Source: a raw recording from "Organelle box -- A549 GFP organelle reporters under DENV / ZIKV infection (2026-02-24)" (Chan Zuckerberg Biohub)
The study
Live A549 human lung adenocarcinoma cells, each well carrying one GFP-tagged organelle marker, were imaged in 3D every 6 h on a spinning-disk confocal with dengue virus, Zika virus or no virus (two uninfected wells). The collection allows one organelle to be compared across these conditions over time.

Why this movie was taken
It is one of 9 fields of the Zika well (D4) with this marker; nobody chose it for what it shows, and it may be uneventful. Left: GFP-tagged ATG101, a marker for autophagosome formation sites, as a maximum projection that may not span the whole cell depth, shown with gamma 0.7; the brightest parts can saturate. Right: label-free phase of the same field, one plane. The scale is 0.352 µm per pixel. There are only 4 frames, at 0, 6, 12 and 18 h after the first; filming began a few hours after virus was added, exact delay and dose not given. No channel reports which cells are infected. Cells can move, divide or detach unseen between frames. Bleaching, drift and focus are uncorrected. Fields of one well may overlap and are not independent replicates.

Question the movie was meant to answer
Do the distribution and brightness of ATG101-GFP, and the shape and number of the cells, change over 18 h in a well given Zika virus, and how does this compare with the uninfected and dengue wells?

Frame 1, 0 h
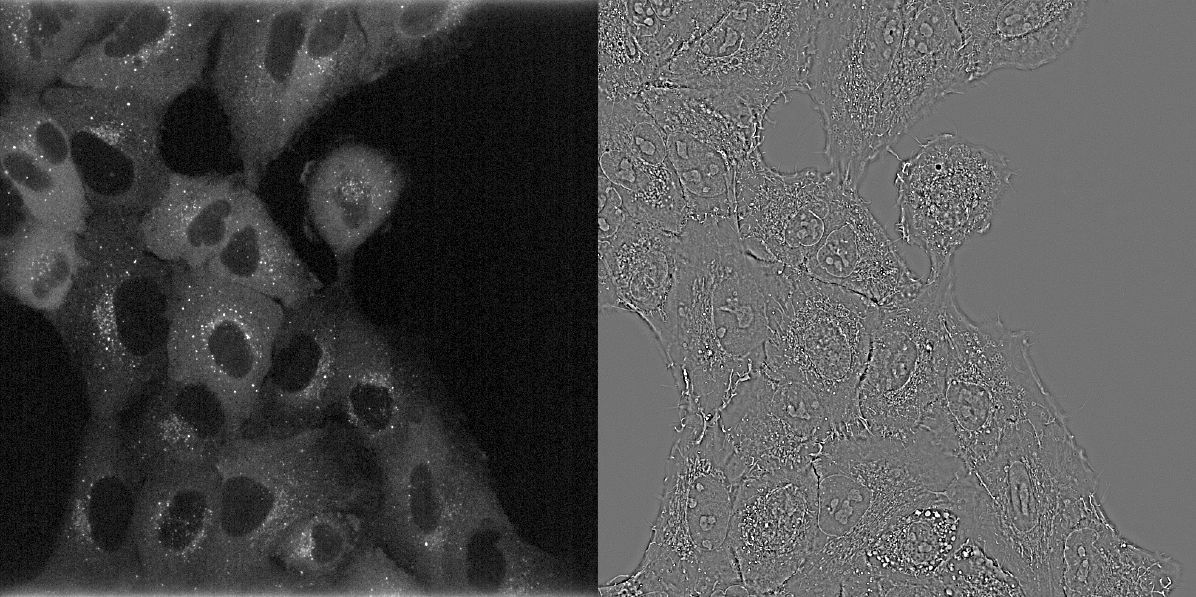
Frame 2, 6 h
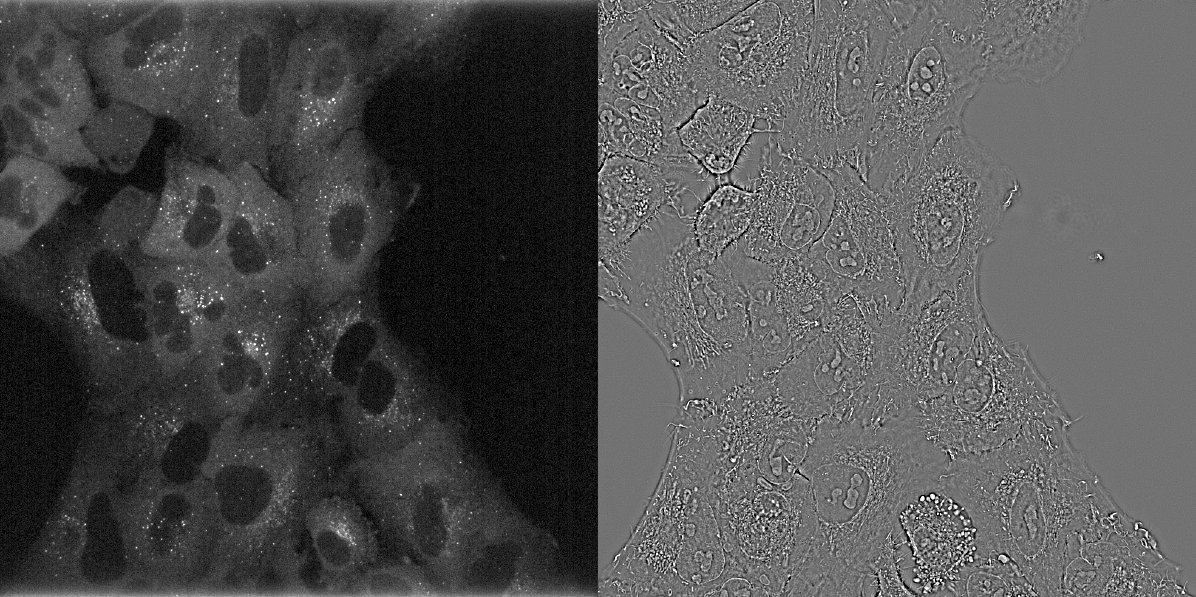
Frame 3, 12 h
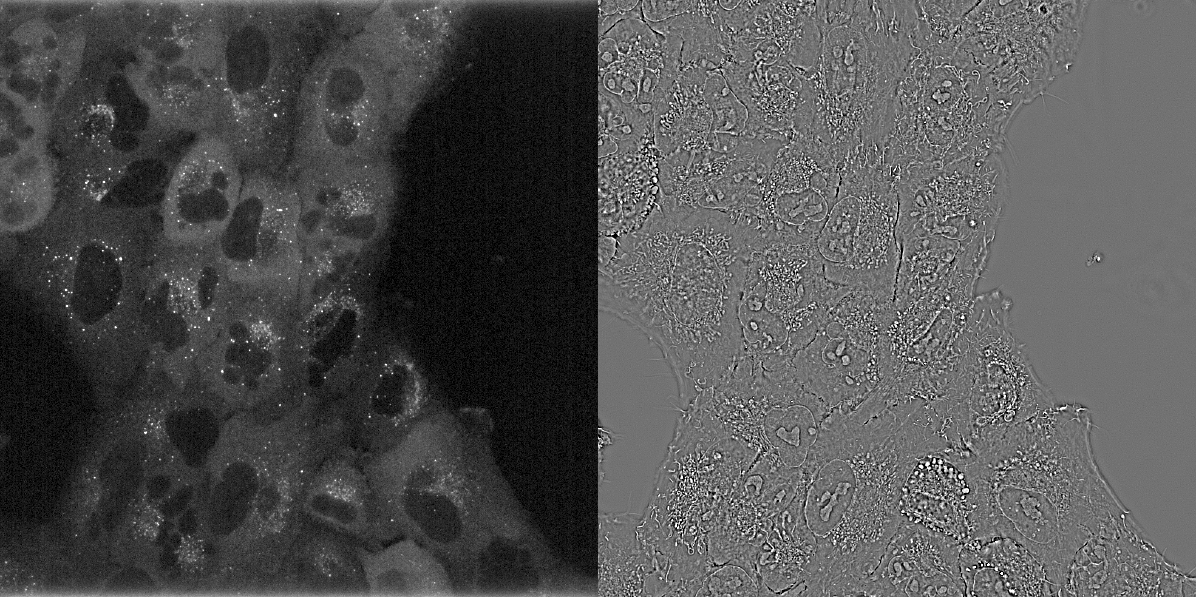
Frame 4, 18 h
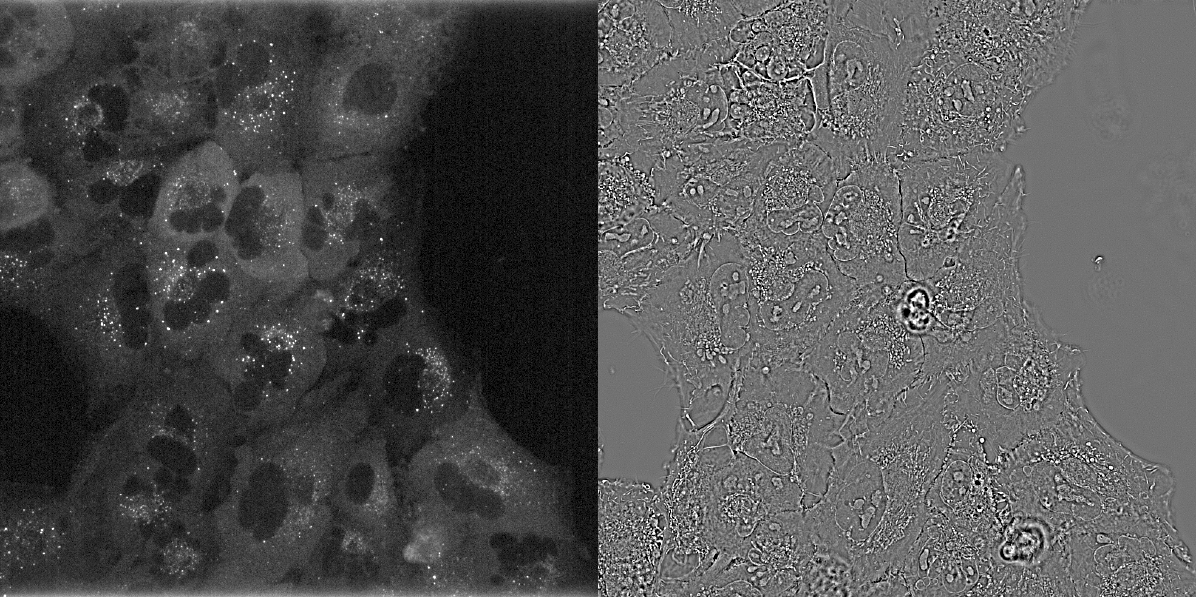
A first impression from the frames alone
Nuclei appear to become lobed in followed cells with no sign of division. Seen: two touching cells stand out by their brighter haze in every frame. At 0 h one has a slightly notched nucleus and the other a nearly oval one. By 12 h the left nucleus curves round a mottled, punctate zone and the right one is flattened against a grey body. By 18 h both are strongly lobed. The pair stays a pair. The edge cell likewise goes from one oval nucleus at 6 h to several nuclear profiles around a speckled cluster at 12 h. Inference: these nuclei were probably pushed or pulled out of shape in interphase by something growing beside them, so faulty mitosis is not needed to explain every lobed nucleus in this field. Known: Zika can gather ER into a juxtanuclear compartment that dents the nucleus (PMC8699624). Identity across 6 h gaps rests on haze level and neighbours.

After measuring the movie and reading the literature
Nuclei bend and lobe without visible division
In a well of human lung cells given Zika virus, two neighbouring nuclei followed for 18 hours grew more dented on the side of a granular patch with no visible division; misshapen nuclei were more common there at the end than in uninfected wells, where milder dents also form.

Zika virus gathers the endoplasmic reticulum into a mass beside the nucleus, and in fixed cells that nucleus is typically bean-shaped (PMC8699624). The first reader proposed that this movie catches such bending in living cells, without division. What is missing should come first: there is no stain for infection, ER or chromatin, filming is every 6 h, and there is one well per virus. Cause and mechanism therefore stay inferences.

Of the three cells named, two can be measured. The left nucleus of the bright pair was already notched at 0 h; its solidity fell from 0.905 to 0.742. The right nucleus fell from 0.962 to 0.877, a dent more than strong lobing. In six of six cell-frames from 6 h onward, the largest hollow lies on the side with coarser phase granules and more ATG101 spots. At 0 h, however, the left cell's largest notch faced the other way, and smaller notches mostly do not face the zone. The edge cell goes from one oval to several profiles, but only by eye.

Division is unlikely for the left cell: a bud is seen at its upper end in all four frames and its area does not halve. The right cell also shows no daughter. For the edge cell a failed mitosis remains possible. The GFP panel is a maximum projection, which could hide part of a nucleus under bright haze; single-plane phase shows matching outlines for the pair, but the edge cell's pieces could join out of plane.

Partly blind scoring of tiles gave misshapen nuclei in 13/58 at 0 h and 44/64 at 18 h in three Zika fields, 5/19 and 11/21 in one dengue field, and 4/21 and 14/42 in two uninfected fields. The start is equal and the end differs, but uninfected cells are not clean. When near-oval nuclei were followed from 12 to 18 h, 2 of 7 in this field became clearly lobed or bean-shaped, with one unclear, against 2 of 14 milder cases in uninfected fields, both beside ATG101 puncta. So an ordinary juxtanuclear cluster can also dent a nucleus, and following single cells does not by itself separate the wells.

The best account is the known viral compartment denting interphase nuclei, on top of a real A549 baseline. Live work shows the compartment growing and converging on the nucleus (PMC10754076). What is left as new is small: two living nuclei measured as they dent, one of them becoming multi-lobed. Frequent imaging with chromatin and ER markers in replicate wells, followed by staining for infection, would settle it; the archive's full stacks and nuclear virtual stain could improve the counts now.

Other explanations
1. Ordinary Golgi/centrosome denting plus crowding and A549 nuclear irregularity, as the whole cause (about 20%). For: 2 of 14 followed uninfected nuclei dent beside puncta, 14/42 misshapen, one uninfected cell (other5, upper left) lobed at 0 and 18 h. Against: Zika fields start equal and end at 69%.
2. Mitosis or mitotic slippage between frames (about 10% for the pair, 35% for the edge cell). For: 6 h gaps; multi-profile nuclei. Against for the pair: bud seen in 4 of 4 frames in the left cell; no halving of area.
3. Well effect other than virus, e.g. density (about 15%). Not excludable with one well per virus; dengue's rise in the same direction argues mildly against.
4. Nuclear breakdown in early death (about 10%). For: rounded debris at 18 h. Against: followed cells stay flat, nucleoli visible.
5. Projection, focus or identity error (under 10% for the pair, 20% for the edge cell). A maximum projection can fill a nuclear hole with haze or puncta lying above it and so mimic a dent or fragments. Single-plane phase shows the same outline in the pair; the edge cell's lobes may join in another plane.

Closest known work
PMC8699624 (passages opened) is nearest: Zika gathers ER into a toroidal viroplasm (23% of infected cells at 12 h, 79% at 24 h) and 'the nucleus is typically distorted into a concave bean-like shape adjacent to the viroplasm'; dengue similar but apparently slower; the few mitoses look normal. Same: side, shape and time scale. Left as new: the same living nuclei followed (2 measured), and multi-lobed profiles, which the passages read do not describe.
PMC10754076 (passages opened): live Zika ER clusters merge and converge beside the nucleus; no nuclear-shape measure in passages read.
PMC13288479 (passages opened): Zika and West Nile vesicles cluster on one side of the nucleus in A549; shape measured is the vesicle area.
PMC13517270 (passages opened): NS3 alone builds a similar compartment; no match for deform, indent, lobed or bean.
PMC9640912 (passages opened): live dengue ER reporter; no lobing in passages read.
PMC7381349 (passages opened): Zika organelle changes; no nuclear-shape result in passages read.
PMC5180086 (listing only): Zika mitosis abnormalities in neural progenitors; supports the mitotic rival.

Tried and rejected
Automatic segmentation of dark holes leaked into gaps between cells; not used. First Otsu outlines were cut by boxes or merged; replaced by half-contrast outlines. Those also failed on the edge cell at 12 and 18 h, an uninfected bright cell at 6 and 12 h, a lobed uninfected cell at 0 and 12 h, and several nuclei in a check, so a check is tallied by eye. The claim that dents are absent in followed uninfected cells was tested and rejected (2 of 14). Folder other8 was not opened as a named movie and was left out.

